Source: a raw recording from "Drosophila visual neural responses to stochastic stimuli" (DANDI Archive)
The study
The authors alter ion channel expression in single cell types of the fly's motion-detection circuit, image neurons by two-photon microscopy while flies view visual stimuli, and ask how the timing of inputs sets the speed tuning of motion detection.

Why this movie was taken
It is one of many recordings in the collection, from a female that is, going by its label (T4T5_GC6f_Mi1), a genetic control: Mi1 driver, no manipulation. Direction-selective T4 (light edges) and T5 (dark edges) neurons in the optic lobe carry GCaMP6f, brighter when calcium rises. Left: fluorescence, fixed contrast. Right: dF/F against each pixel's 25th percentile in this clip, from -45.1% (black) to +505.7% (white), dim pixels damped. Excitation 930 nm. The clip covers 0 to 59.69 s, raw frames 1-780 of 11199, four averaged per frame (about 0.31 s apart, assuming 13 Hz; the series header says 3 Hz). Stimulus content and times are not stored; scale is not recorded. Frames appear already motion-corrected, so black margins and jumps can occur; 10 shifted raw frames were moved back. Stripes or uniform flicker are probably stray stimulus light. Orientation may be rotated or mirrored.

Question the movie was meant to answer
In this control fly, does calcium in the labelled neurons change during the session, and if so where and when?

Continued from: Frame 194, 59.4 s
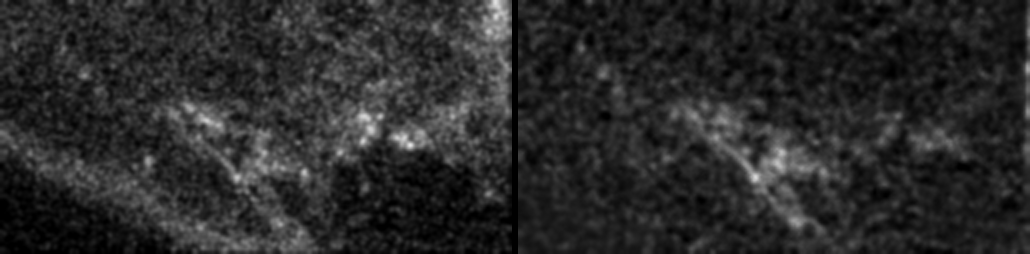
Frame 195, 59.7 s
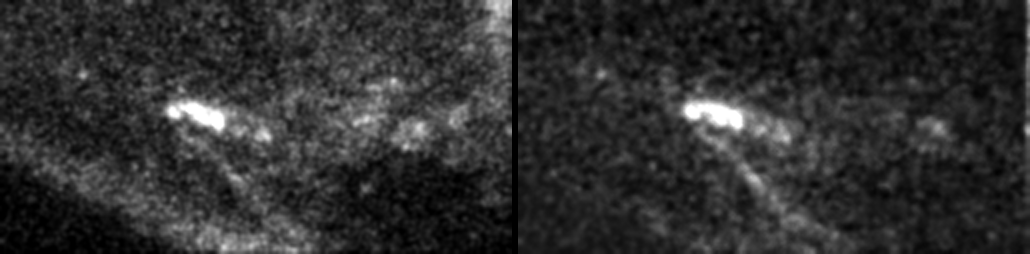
The fifth T4/T5 response has concentrated into one group of terminals. At 59.4 s calcium was moderate and scattered; by 59.7 s a compact row of beads, at the end of the thin process away from the dense strip, is about fivefold or more above baseline. Beads nearer the gap have mostly dimmed, though one border cluster stays raised.

The thin process was already lit at 59.4 s and remains raised, so it is probably axons whose presynaptic swellings fill as depolarisation opens their voltage-gated channels. The activity has moved away from the gap through the sites used by the first wave, which also joined a beaded band to a process running toward the strip. With the light outside the tissue still climbing, the same bright-edge motion has probably returned. The strip's gap end is starting to brighten, where its rise began in the first wave, but the increase is too weak to confirm dendritic drive.

Across the clip, calcium in this control fly rises in five brief episodes, four of them complete, separated by quiet.

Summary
T4 and T5 neurons compare differently timed inputs from neighbouring visual columns. Preferred motion depolarises them, and calcium enters their neurites. Here they rested until about 10.5 s, then responded in five brief episodes. The first (10.8 to 13.2 s, with traces until 14.5 s) moved away from the gap and involved the dense strip and thin, probably axonal, processes. The second (22.8 to 25.2 s) began at the gap's border and took the same general direction without the strip. The third (32.9 to 35.7 s) swept from the far margin toward the gap, and the strip joined in the same order. The fourth (45.8 to 48.6 s, with traces until about 50 s) also moved toward the gap, without the strip. The fifth began at 59.1 s at the gap's border, resembled the first, and was cut off by the clip's end. Light in tissue-free regions rose with the first, third and fifth episodes, fell with the second and fourth, and held steady through most of each pause, so bright and dark edges probably alternated on the screen. Ordered handover between terminals fits those edges crossing a retinotopic map. Times assume 13 Hz.

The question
Yes, calcium changes in this control fly, and the movie answers where and when clearly within this plane and clip. Terminal-like beads rise several-fold, thin processes less, and the strip clearly only in the first and third episodes. The 0.0 and 20.9 s frames show rest, the later one lifted slightly by stray light; 33.8 s shows beads at the far margin and the strip's far end; 46.8 s shows a cluster and second arm without strip activity; 59.7 s shows a compact bead row and its process. Focus changes could alter amplitudes but not readily these ordered sweeps. Two other flies with the same label respond at nearly the same five times, which makes visual drive very likely. Without stimulus records, motion tuning and the role of Mi1 cannot be tested, and controls alone cannot show a manipulation's effect.

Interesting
First, strip involvement follows the light: active when it rises, silent when it falls, whichever way activity travels. This fits T4 dendrites in medulla layer 10, driven by bright edges (PMC7069908), with T5 carrying the other waves, in a four-stimulus cycle of two polarities and two directions. In the two other control flies the strip also rises much more in the first and third episodes than in the second and fourth. Confidence is moderate; align later repeats to stimulus records and label T4 and T5 separately.

Second, the strip had nearly returned to background by 35.4 s, while thin processes were still well raised and a border bead stayed lit at 35.7 s. Calcium may clear more slowly in axons and terminals, or these may serve columns driven last, outside the field. Confidence is low; image dendrite and terminal of single cells at higher speed.

Third, two border beads that opened the second wave closed the fourth. The brighter one lost about half of its signal within 0.3 s in the second but took more than a second in the fourth. The same swelling should clear calcium equally fast, so drive probably lasted longer when the edge ended there. Confidence is low because focus varied and different cells may overlap; map receptive fields and repeat both directions with a calcium-independent reference fluorophore.

